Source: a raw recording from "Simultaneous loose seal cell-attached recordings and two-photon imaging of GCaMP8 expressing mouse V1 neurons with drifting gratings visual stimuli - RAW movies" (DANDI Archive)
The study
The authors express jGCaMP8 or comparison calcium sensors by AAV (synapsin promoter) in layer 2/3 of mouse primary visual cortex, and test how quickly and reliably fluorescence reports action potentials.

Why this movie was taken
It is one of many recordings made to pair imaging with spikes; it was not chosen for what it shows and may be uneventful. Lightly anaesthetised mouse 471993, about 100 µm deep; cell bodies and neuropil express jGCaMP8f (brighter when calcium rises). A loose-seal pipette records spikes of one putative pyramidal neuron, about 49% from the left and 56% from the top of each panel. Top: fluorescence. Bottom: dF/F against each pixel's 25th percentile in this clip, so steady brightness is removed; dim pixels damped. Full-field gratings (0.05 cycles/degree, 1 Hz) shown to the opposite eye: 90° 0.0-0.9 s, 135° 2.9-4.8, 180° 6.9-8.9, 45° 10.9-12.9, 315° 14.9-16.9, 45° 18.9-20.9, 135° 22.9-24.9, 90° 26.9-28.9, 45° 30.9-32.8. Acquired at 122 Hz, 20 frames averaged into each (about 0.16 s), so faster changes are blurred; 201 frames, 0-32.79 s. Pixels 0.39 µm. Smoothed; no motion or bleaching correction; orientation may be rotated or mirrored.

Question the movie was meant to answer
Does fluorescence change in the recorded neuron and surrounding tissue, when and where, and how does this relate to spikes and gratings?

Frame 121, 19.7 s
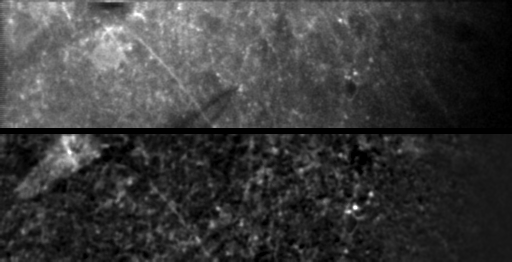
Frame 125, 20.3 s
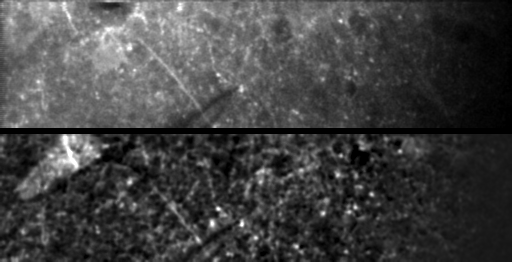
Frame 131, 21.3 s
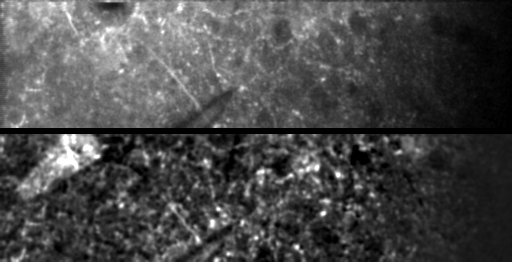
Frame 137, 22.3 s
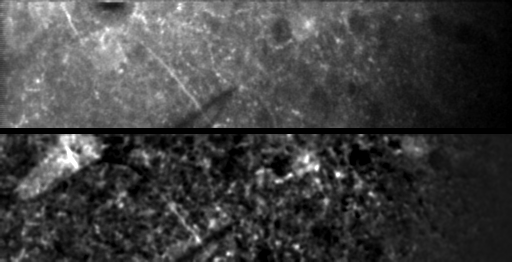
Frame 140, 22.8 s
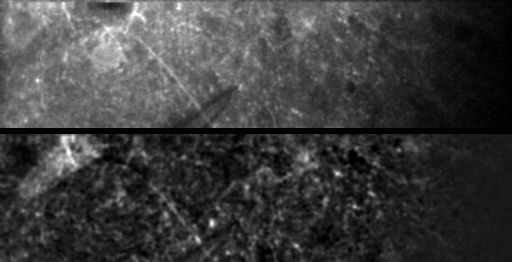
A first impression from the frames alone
A punctum beside a quiet soma appears during two separate 45° gratings and is not evident at other times. Seen in frames: a compact spot at the same place on the soma's edge is bright at 19.7, 20.3 and 20.5 s (second 45° grating). It is not evident at 21.3-23.8 s or at 28.0-30.8 s, which include 135° and 90° gratings, and it is bright again at 31.8 and 32.8 s (third 45° grating). The soma itself gains little dF/F. A different punctum nearby stays bright at 21.3-22.5 s, so loss of light does not explain the dimming. Inference: an orientation-selective bouton or spine, possibly a perisomatic contact, with the tuning the recorded neuron seems to prefer. The notes do not mention it. Caveat: the plane slid at about 21.1-21.3 s, so its first disappearance could be defocus; the final appearance came with the tissue fairly still.

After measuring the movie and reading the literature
A bright speck lights up twice beside neuron
One speck about 2 µm across beside a quiet nerve cell in mouse visual cortex brightened twice, in 2 of the 2 showings of 45° stripes for which it was near focus, but two showings in a drifting focal plane cannot establish that it prefers that angle.

The test this claim most needs cannot be run. To say that a spot prefers 45°, each direction must be seen several times in the same plane. Here the plane wanders, and most directions were never seen at the depth where the spot was brightest.

What is seen is one punctum beside the upper-right edge of a dim soma. It brightened in 2 of the 2 45° gratings shown while it was near focus: from 1.0 to about 1.75 times its surround at 19.8-21.0 s, and from 1.09 to 1.54 at the end. Both rises peak at the same pixel and measure 2.2-2.4 µm across. Soma and surround do not follow.

Focus alone is unlikely. Rising frames of the first event have close texture matches (0.93-0.95) in which the spot is dim, and second-event frames match 90° frames at about 0.95, where it is only partly raised. Depth predicts 1.13 and 1.07-1.22; observed values are 1.74 and 1.54, while the largest cross-validated error is 0.18. Against this, the plateau matches less well (0.88-0.92), its fall overlaps a slide of the plane, and the shape differs between events. Some axial motion therefore contributes. Averaging 20 raw frames blurs onsets and mixes small movements but would not make a spot that is absent at matched depth; the dF/F panel was not used, and display clipping only lowers the first peak.

The selectivity claim fares worse. During 90° the spot reached 1.23 where depth predicts 1.09, a small rise of its own; my first predictor hid this because it had been trained on those frames. The second event was only fourth of 49 rises in its window. Two random bursts would both fall in 45° about 7% of the time before selection. Of 379 puncta, 4 had repeated events that were all inside gratings, and just 1 of those 4 repeated the same direction. On the other side, at the stricter threshold the only twice-active punctum was a 45°+45° one.

No other movie shows this site. In 3 others, no strongly direction-locked punctum was found, and a few weak ones, with injected spots recovered 40 of 40.

The recorded neuron's axon is an unlikely source, as the spot outlasted its last spike by about a second. Bouton or spine, contact with the soma, and cause remain untested.

The passages read of the source paper treat neuropil as contamination and do not report this spot. The nearest paper opened, PMC8918919, already shows many orientation-selective thalamic boutons in mouse V1. What remains is one real, ordinary event pair.

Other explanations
1. Focus alone (about 10%): against, the depth matches and predictions above; for, slide, lobes, imperfect match. 2. Spontaneous bursts coinciding with 45° (about 35%): 45° fills about 3.9 of 14.6 near-focus seconds, so two random onsets both fall there with p about 0.07 (my arithmetic) before allowing for selection. Of 379 puncta after frame 97, 10 have two or more sustained events at threshold 0.2; only 4 of those have every event inside gratings, and 1 of the 4 is 45°+45° (the others 135°+45° twice and 90°+45°). A further one had both 45° gratings plus a blank. At threshold 0.3 the only punctum with two events is a 45°+45° one (coordinates not printed). Event starts are mostly in blanks there, but plane slides inflate those counts. Elsewhere, onsets inside gratings were 0.47 and 0.59 against a time share of 0.49; the third movie had only 5 events. 3. A broadly tuned visual response (about 25%): for, the 90° rise (1.23 against 1.09 predicted). 4. The recorded neuron's own axon (about 5%): it fired in both events, but the spot stays bright for about 1.1 s after that cell's last spike at 19.9 s. Rivals 2-4 are kinds of real activity. 5. Bleaching, saturation, scaling: against, ring not changing in step; clipping only lowers event 1.

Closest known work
Nearest, opened: PMC8918919, two-photon calcium imaging of thalamic (LPN, LGN) boutons in mouse V1 with drifting gratings; 35.6% of LGN and 49.6% of mixed boutons in layer 2/3 are orientation selective. Same: single-bouton grating responses in layer 2/3 of V1. Differs: known thalamic origin and statistics; ours is one punctum of unknown origin, labelled by local AAV-synapsin, in two trials. Left as new: nothing in kind, only this unproven instance. Also opened: PMC5792425, layer 2/3 bouton size dynamics; no bouton tuning in the passages read. Abstracts only: PMC10703439, orientation preferences of spines in ferret visual cortex; PMC10963032, chandelier cells in mouse V1, weakly selective.

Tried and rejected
Finding this field in the same mouse's other movie: no overlap. Strict search for direction-locked puncta: no positive control, redone with injected spots. First depth predictor: it was trained on the 90° frames, so its match to 90° was partly circular; redone with those left out and with blocked cross-validation. Tuning from the first 15 s: the plane was elsewhere.

